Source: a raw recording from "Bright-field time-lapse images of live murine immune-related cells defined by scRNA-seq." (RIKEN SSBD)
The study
Single live mouse cells were filmed in bright field (Nikon Ti2-E, 20x objective), then isolated by an automated cell picker and profiled by single-cell RNA sequencing, which gave each cell its type. One set covers three cell lines; the other, which includes this movie, covers primary peripheral blood mononuclear cells (CD4+ T, CD8+ T and B cells).

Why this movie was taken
It is one of many recordings made to pair a live cell's images with its sequencing-defined type, and was not chosen for any event. It shows one primary CD8+ T cell, unlabelled; any other cell in view is of unknown type. Grey levels are optical contrast and depend on focus; there is no reporter. Single panel, one focal plane, 30 frames, 1 min apart, 0 to 29 min. The field is 32 x 32 µm, enlarged 4x (bicubic) from 100 x 100 pixels, 0.08 µm per pixel as shown, with fixed contrast and no frames dropped or averaged. The crop appears re-centred on the cell (inferred), so travel across the dish cannot be read. No treatment or stimulus is recorded; medium, temperature and substrate are unknown.

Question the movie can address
What do the cell's outline and internal bright-field texture look like over 29 min, and do they change?

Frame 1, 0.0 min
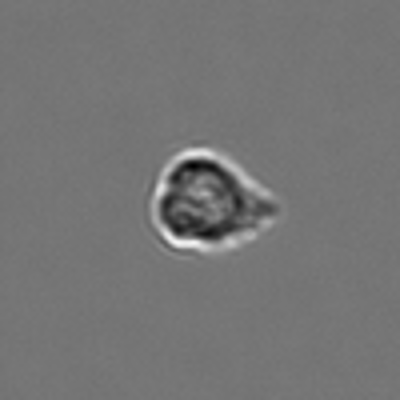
This is a single primary mouse CD8+ T cell, a circulating lymphocyte whose T-cell receptor and CD8 co-receptor survey MHC class I on other cells. Resting cells of this type are known to be small, with a compact nucleus filling most of the volume and a thin rim of cytoplasm holding mitochondria and the centrosome. An actomyosin cortex under the membrane sets their shape: in motile T cells, actin polymerisation pushes out a front while myosin II contracts the rear into a narrow uropod. With no stimulus recorded, the movie asks how much outline and internal texture change spontaneously over half an hour.

At the start the cell is already asymmetric. Its rounded body, about 7 to 8 µm across, tapers on one side into a blunt point, making the cell about 10 µm long. The mottled, rounded interior of the body is probably mostly nucleus with its uneven chromatin, and the taper would then be largely cytoplasm, though neither can be identified without a label. A continuous, sharply defined edge suggests an intact cell. The point could be a uropod, a forming protrusion or an adhesion to the substrate; one still frame cannot tell these apart.

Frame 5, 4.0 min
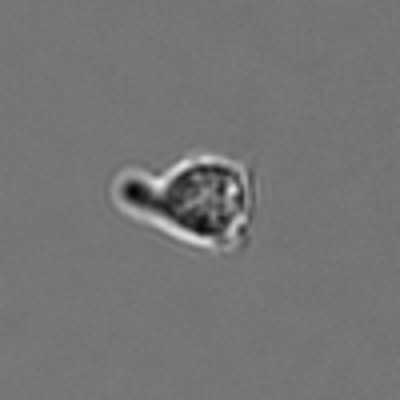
The T cell switches from slow to fast crawling as it builds a rear. Judged against the fixed background texture, it moved about 3 µm per minute until 3 min and about 10 µm in the next minute, always roughly toward the side of the initial taper, which was therefore probably a leading protrusion. Passive drift could account for part of the slow phase.

The taper gave way to a spindle by 1 min, with a faint, out-of-focus lobe beside its front. At 2 min the cell had a waist and its long axis had swung steeply, although its course barely changed. By 3 min it was back near its first orientation, with a blunt, dense end opposite a thin, uneven margin. By 4 min that blunt end had narrowed into a knob on a short neck, making the cell about 11 µm long.

This hand-mirror form, with the knob trailing, matches migrating T cells, in which myosin II squeezes the rear into a uropod while actin pushes out a thin front. The knob is therefore probably a uropod and the nucleus probably remains in the body. Whether the neck formed before or after the speed-up cannot be told at one-minute spacing.

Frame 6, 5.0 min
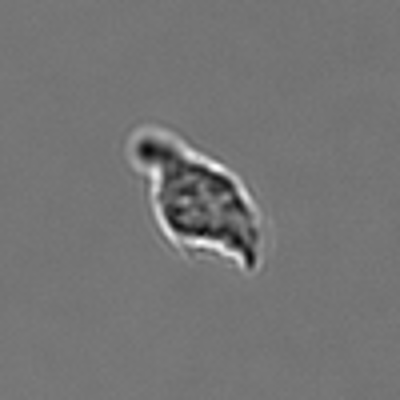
The T cell crawls fast behind a steering front, covering about 15 µm in a minute and bending its course by roughly 40 degrees, with its long axis turning by 30 to 40 degrees in the same sense. The knob trails the movement and was carried nearly 13 µm with the cell, which favours a uropod over a fixed tether; persistence from 4 min also counts against a bleb, since blebs usually retract within a minute or two. Its halo is softer than the sharp edge of the body, so it may sit at a different height; uropods of other crawling lymphocytes are often lifted off the substrate.

At the opposite end, the broad margin has given way to a narrow, pointed extension, and the cell is now about 13 to 14 µm long. The extension points along the direction of travel, so it is a leading protrusion, probably driven by local actin polymerisation, and not a trailing adhesion stretched by the body. The mottled interior has elongated with the body, consistent with a deformable nucleus, though its rearranged texture could partly reflect focus.

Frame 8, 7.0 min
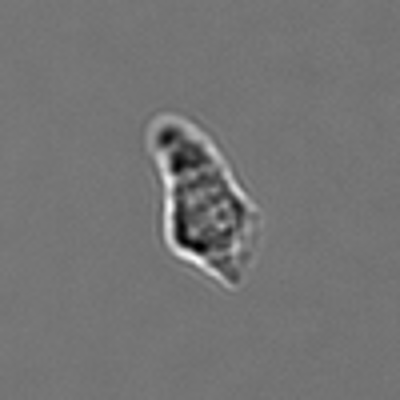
The T cell holds a straight course while its front is remade from minute to minute. It moved about 12 µm and then about 8 µm, both within a few degrees of the 5 min direction. By 6 min the pointed extension was gone and the body had become compact, with two soft-edged, rounded lobes at its leading side, probably protrusions lifted out of focus, either blebs driven by cortical contraction or actin-based ruffles. By 7 min they are no longer distinct; a thin, faint margin and a pointed corner occupy that end, and the cell is again 13 to 14 µm long. Because the cell travels most of its own length each minute, the earlier fronts were passed over, and each new one was built further along the path.

The dense knob persists at the trailing end, further supporting a uropod. Its narrow neck, still present at 6 min, has broadened into a smooth taper, so myosin-driven constriction there has probably eased and cytoplasm, perhaps with organelles, has filled it. The banded interior could reflect a deformed nucleus or displaced organelles, but focus may contribute.

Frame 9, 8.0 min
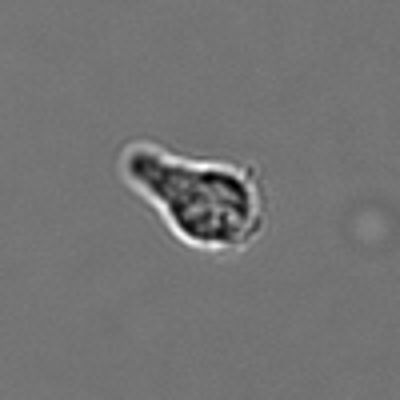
The T cell shortens while still moving fast, its rear catching up with its front. It advanced about 11 µm on its earlier course, and the knob now sits where the pointed front stood at 7 min, so the cell has crawled over a full length. The change from a stretched form to a compact hand-mirror about 12 µm long cannot therefore be read as simple withdrawal of that front.

Its long axis has turned by roughly 35 degrees although its path over the minute did not. The rear has swung to one side, and the front faces a new direction that the path has not yet taken.

The blunt front carries only a thin marginal sliver and a tiny projection at one corner, probably small ruffles, so front actin appears to be remodelled within a minute. The dense, soft-edged knob persists and the taper behind it has narrowed into a stalk, suggesting that rear contraction has returned and that the easing at 7 min was transient. The banded interior has become rounder, with curved texture filling the body. A deformable nucleus that recovered its shape as stretch was released would fit, but focus and moving organelles could contribute.

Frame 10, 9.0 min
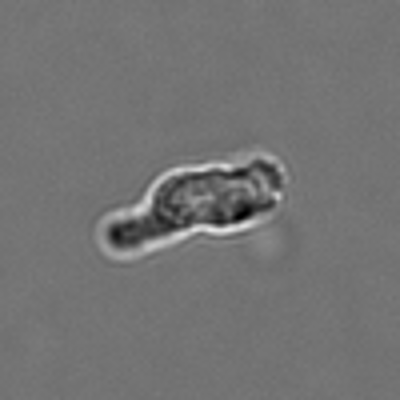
The T cell turns onto a new course and stretches along it, reaching about 15 µm, its longest so far, while its body narrows from roughly 6 to 5 µm. It moved about 8.5 µm in the minute, its path bending by about 50 degrees as the long axis swung by about the same amount. The front had already faced partly this way at 8 min, so the shift in polarity probably preceded the change of path. A notched front now carries a rounded lobe with curved bands behind it, probably new actin-driven protrusion or a folded ruffle. The knob persists on a longer, stouter stalk, as expected if the front advances faster than the uropod retracts.

A faint out-of-focus spot ahead of the cell at 8 min now lies beside its front. It keeps its place against the background texture, so it is a fixed mark the cell has moved toward, which supports the front/rear assignment.

The mottled interior is elongated and ends in a rounded shoulder where the stalk begins. This fits a deformable nucleus held in the body with little but cytoplasm in the tail, though focus may contribute.

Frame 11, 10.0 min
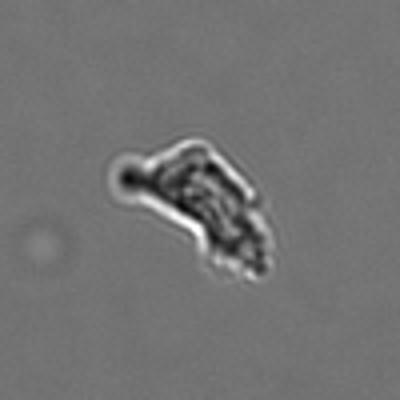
The T cell makes its fastest advance so far, about 18 µm in a minute, and begins a turn by bending. That path followed the direction of its rear half, where the knob stays in line with the back of the body. Its front half now points roughly 60 degrees away, leaving a convex shoulder on one flank and a sharp inner angle on the other. Probably actin assembly moved to one side of the front late in the minute, and the rear has yet to realign. The leading edge is broken into small, ragged projections, consistent with active ruffling.

The stout stalk has shortened and thinned to a tight neck behind a smaller knob, and the cell is about 14 µm long. This suggests that myosin-driven contraction is emptying the uropod forward, so the tail is catching up after the stretch.

The out-of-focus spot, which is fixed relative to the background texture, now lies behind the rear: the cell has crawled past it, front first. In lymph nodes T cells average more than 10 µm per minute [PMC4865483], so a burst at this speed is plausible.

Streaks in the interior follow the bend, fitting a deformable nucleus, though focus contributes.

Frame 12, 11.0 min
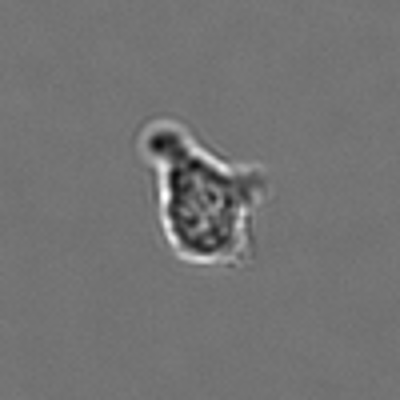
The T cell completes the turn it began by bending: it moved about 12 to 13 µm along the direction its front half already pointed at 10 min. The bent front therefore probably steered the path. The knob now lies where that front tip stood, so the body and rear have flowed past it, and the ragged front was overtaken and replaced, not simply pulled back. Rear contraction catching up would explain why the cell shortened from about 14 to 12 µm while its body widened to roughly 6 to 7 µm.

A soft-edged lobe about 2 µm long now juts from one flank, and a thin, uneven margin runs from near it to a small frayed corner. Actin assembly has probably split between these two sites, so the next direction looks unsettled. The lobe's blur suggests a ruffle lifted off the substrate, but a bleb would look similar.

The uropod-like knob persists on a short, thicker neck and still trails, so rear identity outlasts each front. The streaked interior has become rounded and granular, consistent with a nucleus relaxing, though focus may contribute.

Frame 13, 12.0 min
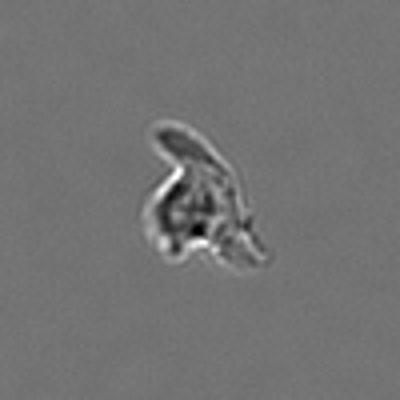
The T cell keeps advancing, about 9 to 10 µm in the minute, but loses its simple outline and becomes three-lobed, spanning about 14 µm. On its trailing side, where the dense knob sat, there is now a smooth, evenly grey lobe about 5 µm long and 2 to 2.5 µm wide. Because it trails the movement, it is most likely a uropod that has relaxed and filled with cytoplasm; its lack of granules suggests few organelles inside. A rear bleb would look similar.

At the leading end the cell has spread a thin, faint sheet crossed by a sharp ridge, probably an actin-rich lamella with a folded ruffle. The soft flank lobe of 11 min is gone. A small, rounded bump with a dark centre closes off the third corner, beyond a concave edge; it could be a bleb or a second, weaker protrusion.

The sheet and bump lie on different sides of the path, so two sites may be competing at the front, with the body cortex drawn inward between them. The rear end has changed form but not its position behind the cell. The patchier interior fits a deformed nucleus, though focus may contribute.

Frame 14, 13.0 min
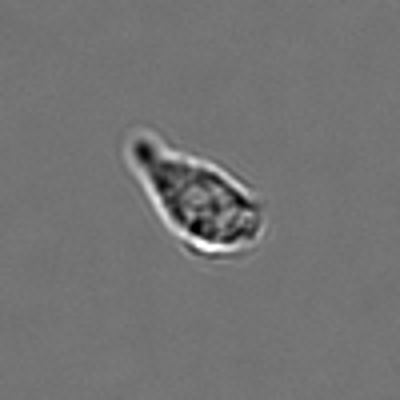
The T cell resolves its competition between protrusions and moves off on a single front-rear axis, about 14 µm in the minute, on a course close to the side of the thin sheet of 12 min. The small corner bump lay well off this path, so the sheet's side probably won. The cell is now a teardrop about 12 to 13 µm long and 6 µm wide. It has left its 12 min footprint entirely, so the frames show the losing site disappearing but not whether it was pulled in or flowed over. The concave edge between the lobes has filled out into a smooth, convex flank, as cortical tension from myosin II would produce. Only a faint, slightly notched margin remains at the blunt front, perhaps a small ruffle.

A compact, dense, soft-edged knob has reappeared at the trailing end, where the smooth lobe lay at 12 min. A uropod that briefly relaxed and then constricted again is the simplest reading; a newly made tail remains possible, since the intermediate steps fall between frames.

The mottled interior again forms a compact oval within the body, consistent with a deformable nucleus recovering its shape, though focus may contribute.

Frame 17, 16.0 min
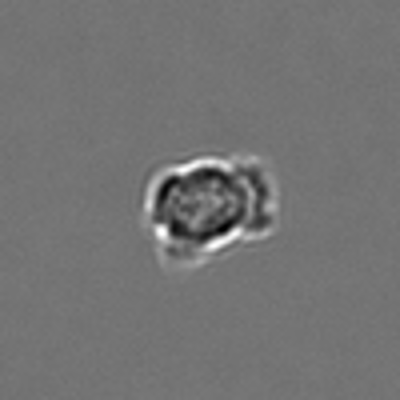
The T cell stalls as it dismantles its hand-mirror shape. It moved about 16 µm to 14 min, then only about 5 µm and 3 µm in the next two minutes, and over the same time it drew in its tail and rounded up. At 14 min the knob had become a smooth grey stalk at the trailing end, with a thin, pointed protrusion at the leading end. By 15 min the cell was rounded, the knob sat against the body without a neck, and the front had become a broad, frilled edge. By 16 min the knob is gone, so its contents were probably absorbed into the body. Loss of a constricted rear and loss of speed therefore go together here, although the order of cause is not shown, and the last slow step could be partly passive drift.

The leading side now carries a scalloped crescent about 6 µm wide, probably an actin-rich lamella or folded ruffle, though merged blebs are possible. A fainter sheet spreads from the flank near the old rear; it could be a second protrusion or a flattened tail. Rear identity has at least lost its visible form. The rounded, finely granular interior fits a nucleus relieved of stretch, though focus may contribute.

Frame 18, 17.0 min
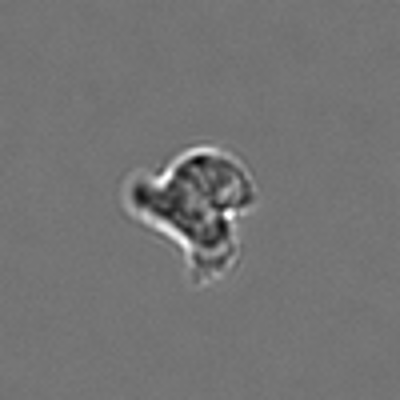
The T cell re-polarises and starts to move again, about 9 µm in the minute, as a dense, soft-edged knob returns at its trailing end. The knob now lies where the scalloped crescent stood at 16 min, so the cell has crawled over that front and the body has advanced beyond it. The uropod probably constricted again after being absorbed, so its loss was brief; a newly formed tail remains possible.

The body is bent. A frayed extension about 3.5 µm wide, crossed by a curved ridge, projects from one flank, roughly at right angles to the path. It is about 12 µm from the place of the fainter sheet of 16 min, so it is probably a new lateral protrusion with ruffling actin and not that sheet left in place. It has not steered this minute's movement.

A sharp cleft separates the frayed extension from a rounded lobe at the leading end, probably where cortex folded inward as the body bent. Mottled texture reaches into that lobe, so it looks like thick cell body, perhaps with part of a deformed nucleus, though focus may contribute.

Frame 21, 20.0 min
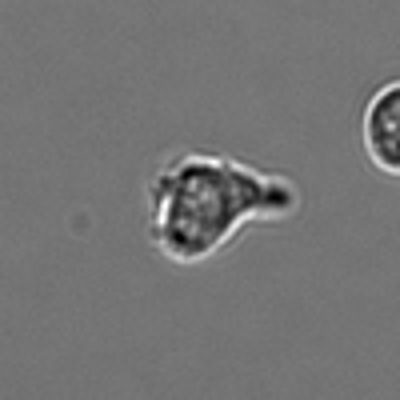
The T cell makes a wide U-turn. It moved about 7 µm, then 14 µm, then 14 µm in successive minutes, and its course swung through nearly 150 degrees, away from the side that carried the frayed extension at 17 min. That protrusion therefore did not steer the cell. By 18 min the cell is oblong, with a small knob behind and a frilled, probably actin-rich front on the new leading side. By 19 min the tail has stretched into a granular stalk ending in a dense knob.

By 20 min the tail axis has turned by roughly 110 degrees within a minute; the uropod has narrowed again and only thin ruffles edge the front. The body points beyond the direction just travelled, so the turn is probably still under way, with the uropod following the path of the front.

A rounder cell of unknown type, ahead at 19 min, lies on the tail side at 20 min. It shifted by several micrometres against the background, or is a different cell, so it is a poor landmark. No contact is visible.

The mottled oval in the body now looks distinct from a wedge of texture near the tail. In other migrating T cells the centrosome lies behind the nucleus [PMC2808253], but neither is identified here.

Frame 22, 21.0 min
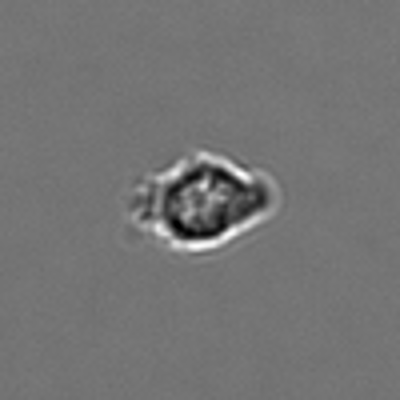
The T cell slows sharply, moving about 5 µm in the minute after two at about 14 µm, and keeps its axis, front first. It pulls in its tail: the narrow neck and dense knob of 20 min have merged into a short, blunt wedge continuous with the body, and the tail end has moved slightly further than the cell centre. At the opposite end, the thin ruffles have grown into a frayed, uneven fringe about 2 µm long, so overall length stays near 12 µm. A fixed background speck lies beside one edge of this fringe and is not part of the cell. Myosin-driven contraction has probably emptied the uropod forward while branched actin builds the front. The tail end still lies in the same direction, so its identity has outlasted the knob this time.

The mottled oval is more compact, with a darker surround, and remains distinct from the tail wedge. This supports two interior regions, probably nucleus and organelle-bearing cytoplasm, although a thicker cell or changed focus could also darken the rim.

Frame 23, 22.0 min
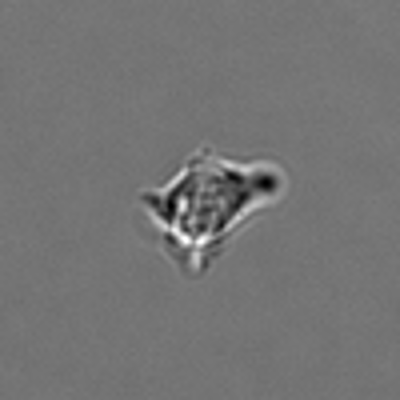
The T cell is still slow, about 5 µm in the minute, and its front splits, going from one broad leading edge to protrusions at separate corners. On the leading side a narrow, dark point now stands 4 to 5 µm beyond the place of the frayed fringe of 21 min, so it has advanced with the cell and is more than a remnant left in place. A faint, fan-shaped sheet about 2 to 2.5 µm deep, crossed by a ridge, has spread from a flank that was smooth a minute ago. This is probably a new actin-rich lamella with a fold; a small bump on the opposite flank could be a ruffle or bleb. As at 12 min, the next direction looks unsettled.

The blunt tail wedge has narrowed again into a neck and dense, soft-edged knob at the trailing end. Myosin-driven constriction of a lasting uropod is the likeliest cause, so any emptying at 21 min was brief or partial. A tight neck with so little movement shows that a constricted rear alone does not guarantee speed.

The compact oval and tail wedge no longer separate clearly, which weakens my two-region reading. The body and nucleus may have flattened as the cell spread, but focus could contribute.

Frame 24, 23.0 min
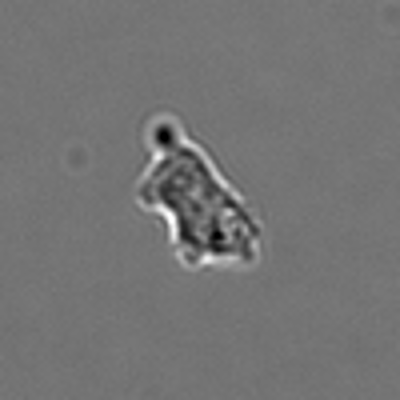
The T cell reverses its course by pivoting around its tail. Its body moved about 9 µm back past the knob, roughly 130 degrees away from the previous course, while the knob itself stayed within about 1.5 µm of its 22 min place. The same uropod has therefore almost certainly persisted, probably anchored to the substrate, as the body swung round it; its direction from the body changed by about 90 degrees. The small bump of 22 min, about 7 µm away, is unlikely to have become this tail.

The cell now has one broad leading edge and a long body about 13 µm from knob to front, with the knob on a tight neck. The new front stands well away from both protrusions of 22 min, and the path ran about 80 degrees from the fan-shaped sheet, so neither clearly won; a new front probably took over between frames. Two rounded corners flank it, probably ruffles or small blebs. A side lobe beyond a concave edge lies nearer the former sheet than the former point and may be what is left of it.

The mottled interior is stretched along the new axis, consistent with a deformable nucleus. Coarser spots near the front could be organelles or folded ruffles, and focus may contribute.

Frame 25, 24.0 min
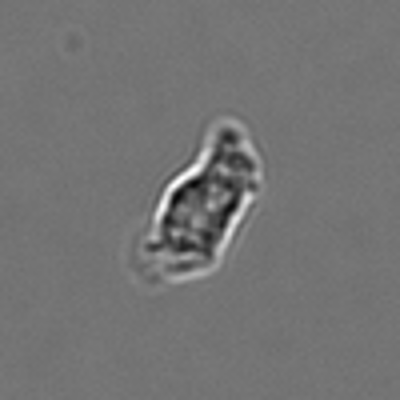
The T cell crawls off with the front it chose at 23 min, about 10 µm in the minute, while its axis turns by another 45 to 50 degrees. The knob, held in place a minute ago, has been released and carried along: it now lies where the front edge stood at 23 min. A faint spot formerly beside the cell now lies well toward the rear; it keeps its place against the background texture, so it confirms front-first movement.

A layered margin with a ridge along it and a fainter sheet at one corner has replaced the blunt front, probably a thin actin-rich lamella with a fold. The side lobe is gone and the concave edge has smoothed, as expected if cortical tension drew in the losing protrusion.

The tight neck has opened into a broad taper ending in a fainter knob, so rear constriction has probably eased as the tail came free. In other T cells, Rho signalling is needed to detach the rear [PMC2808253]. An oval texture now sits in that taper, separated from the mottled body by a paler band. This revives the two-region reading of nucleus ahead of organelles, but a folded membrane or focus could look similar.

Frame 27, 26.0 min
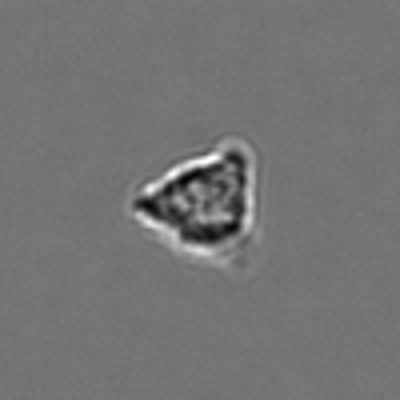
The T cell advances into the ground its front had covered. It moved about 5 µm to 25 min and about 7 µm more to 26 min, both on one course. By 25 min the tail knob had been drawn into a smoothly rounded rear, while the layered margin had grown into a faint, frilled sheet about 5 µm deep at the leading side, probably an actin-rich lamella. By 26 min the sheet is no longer visible and the compact, triangular body, about 10 µm across, is centred where the sheet had been. Cytoplasm and nucleus have therefore probably flowed forward over or into the sheet, and a collapse of the front back toward the body is not needed.

A dense, soft-edged knob is back at the trailing side, so the uropod probably constricted again. A dark, sharp point marks a second corner, perhaps a new front or a competing tail, and a small, faint ruffle marks the third, leaving the next direction unsettled.

At 25 min a rounded, finely textured region lay at the rear with coarser granules ahead of it. If that region is the nucleus, it weakens my 24 min reading of nucleus ahead of organelles, though focus may contribute.

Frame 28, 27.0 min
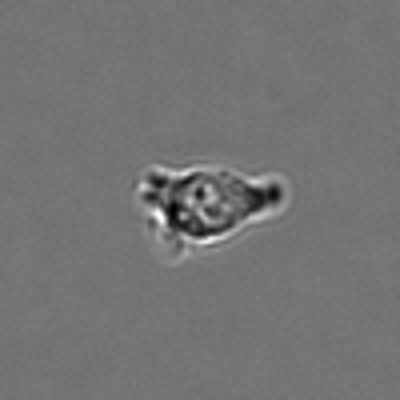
The T cell turns toward the side of its former dark point and resolves its three-cornered shape into one front-rear axis, stretching to about 12 µm. It moved about 7 µm in the minute, its course bending by roughly 40 degrees. The body now covers the ground beside and beyond that point, which was therefore a leading protrusion and not a competing tail. A broad, ragged front faces a dense knob on a tapered neck. The knob travelled about 7 µm and swung by roughly 45 degrees but kept its soft edge, so the uropod probably persisted and realigned behind the new front while myosin II tightened its neck.

Two small, blunt projections now occupy the leading end on the side of the former point. Beside them, a faint, ruffled sheet has spread, probably a thin actin-rich lamella. It lies about 12 µm from the weak ruffle of 26 min, so it is probably new and not that ruffle left in place.

Coarse spots in the front half contrast with finer texture toward the tail, resembling 25 min. This again weakens the nucleus-ahead-of-organelles reading, although chromatin clumps or changed focus could also produce the spots.

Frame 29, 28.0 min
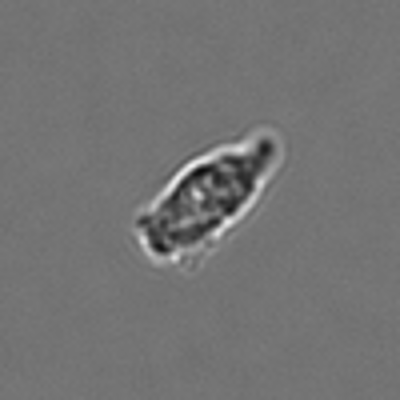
The T cell speeds up, moving about 13 µm in the minute, and lengthens to about 13 µm. Its axis turns by about 40 degrees toward the side where the faint, ruffled sheet had spread at 27 min. Its path continued nearly on its previous course, somewhat to the sheet's side of the axis it had at 27 min. The sheet was probably a lamella whose actin helped to turn the cell, although the turn falls between frames. The cell has left its 27 min footprint completely, so the front and the small, frilled fringe now seen along the adjacent flank were both built further along the path; the old sheet need not have shrunk into the fringe.

The two blunt projections have given way to one small dark nub at the opposite front corner, probably a weaker protrusion site. The dense, soft-edged knob was carried along and swung round behind the body, again fitting a lasting uropod that realigns behind its front. Its neck has broadened into a shoulder, so myosin-driven constriction there has probably eased.

Coarse mottling now extends through most of the body, so the front-to-tail contrast of 27 min is lost. That gives no support to either nuclear position, and focus may contribute.

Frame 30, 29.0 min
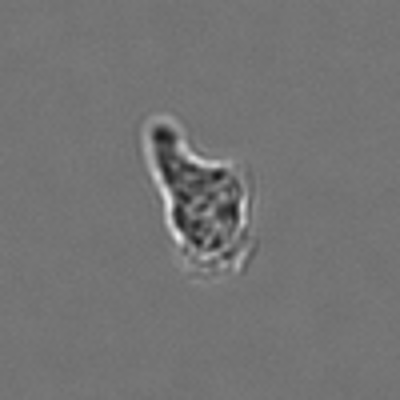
The T cell ends the movie still polarised, crawling and turning. It moved about 9 µm in the last minute on a course bent by nearly 70 degrees, toward the flank that carried the small frilled fringe at 28 min, and its tail axis swung by 75 to 80 degrees. A faint, ridged sheet about 6 µm wide and 2 µm deep, probably an actin-rich lamella with folds, now edges the leading side. It stands about 11 µm beyond the place of the earlier fringe, so it is new membrane further along the path, although the fringe may have marked the side toward which polarity was shifting.

The dense, soft-edged knob now ends a broad taper, bent along one concave flank, as expected if a lasting uropod is still swinging in behind the new front. It travelled about 11 µm if it is the same knob. The small nub of 28 min, about 5 µm away, could instead have become a new tail; one-minute sampling cannot exclude this.

The body is about 6 µm wide and coarse mottling reaches the tail base, so the nucleus remains unplaced. Over 29 min the cell covered more than 250 µm of path without visible loss of its intact edge, consistent with a live, motile cell.

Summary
This CD8+ T cell crawls as a spontaneously polarised, amoeboid lymphocyte. The crop follows the cell, but the background texture stays fixed and shows the travel: about 9 µm per minute on average, a path of about 266 µm and a net shift of about 139 µm in 29 min. It nearly always moves with its dense knob behind, so the knob is probably a uropod narrowed by myosin II and the opposite side an actin-driven front. The cell was slow (about 3 µm per minute) until 3 min, then formed the knob and sped up by 4 min. It peaked at about 18 µm per minute at 10 min, when it was stretched and bending into a turn. It became three-lobed at 12 min, and one axis returned by 13 min. It stalled and rounded up at 15 to 16 min as the knob vanished, then moved off at 17 min with a knob again. It made a U-turn from 17 to 20 min, slowed at 21 and 22 min, and at 23 min reversed by pivoting around a stationary knob. At 26 min the body filled the ground its sheet had covered at 25 min, and the cell ended turning behind a thin, ridged sheet. It often moves about its own length each minute, so most fronts were overtaken and replaced, not seen to retract. Slow passive drift may add a little, but the course turned with the cell's own axis.

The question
Both outline and texture change, almost every minute. The movie answers clearly for outline: tapered at 0 min, elongated with a stalk at 9, rounded with a scalloped front and no knob at 16, knobbed with a side lobe at 23, and bent with a broad tail at 29. It answers partly for texture. A mottled, rounded interior at 0 min becomes elongated at 9, finely granular at 16, patchy with coarse spots at 23 and coarsely mottled at 29. Some of this probably reflects a deforming nucleus and moving organelles, but one focal plane cannot separate that from changes in height or focus, and the nucleus was never identified.

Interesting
1. The rear outlasts many fronts. Between 22 and 23 min the knob stayed within about 1.5 µm while the body swung past it, which strongly suggests one persistent, anchored uropod there. Before 4 min, from 15 to 16 and from 24 to 25 min, with no constricted knob at the later frame, the cell moved at only about 3 to 5 µm per minute, so a constricted rear may help speed. It is not sufficient, since the cell was also slow at 22 min with a tight neck. Confidence is high for the pivot and moderate for the link to speed. Imaging every few seconds with a uropod marker such as CD44 (PMC2808253) plus myosin II would test both.

2. Protrusion direction predicts turning only sometimes. The bent front at 10 min pointed along the next path, and at 12 to 13 min the cell moved toward its thin sheet. The frayed extension at 17 min did not steer, and at 23 min the cell went well away from the fan-shaped sheet of 22 min. Confidence is moderate at this sampling. An actin reporter at high frame rate, with local Rac photoactivation, would show which protrusions lead.

3. The cell is persistently motile with no recorded stimulus. Two other CD8+ T cells from the same dataset also took hand-mirror shapes, though one rounded up at about 20 min, while one B cell stayed round. T cells are known to polarise spontaneously on the integrin ligand ICAM-1 (PMC2808253), so this could reflect the substrate, serum, isolation or an activated or memory state. The activity is certain; its cause is unknown. Comparing movement with each cell's own transcriptome, and filming sorted naive and memory cells on defined substrates, would separate these.

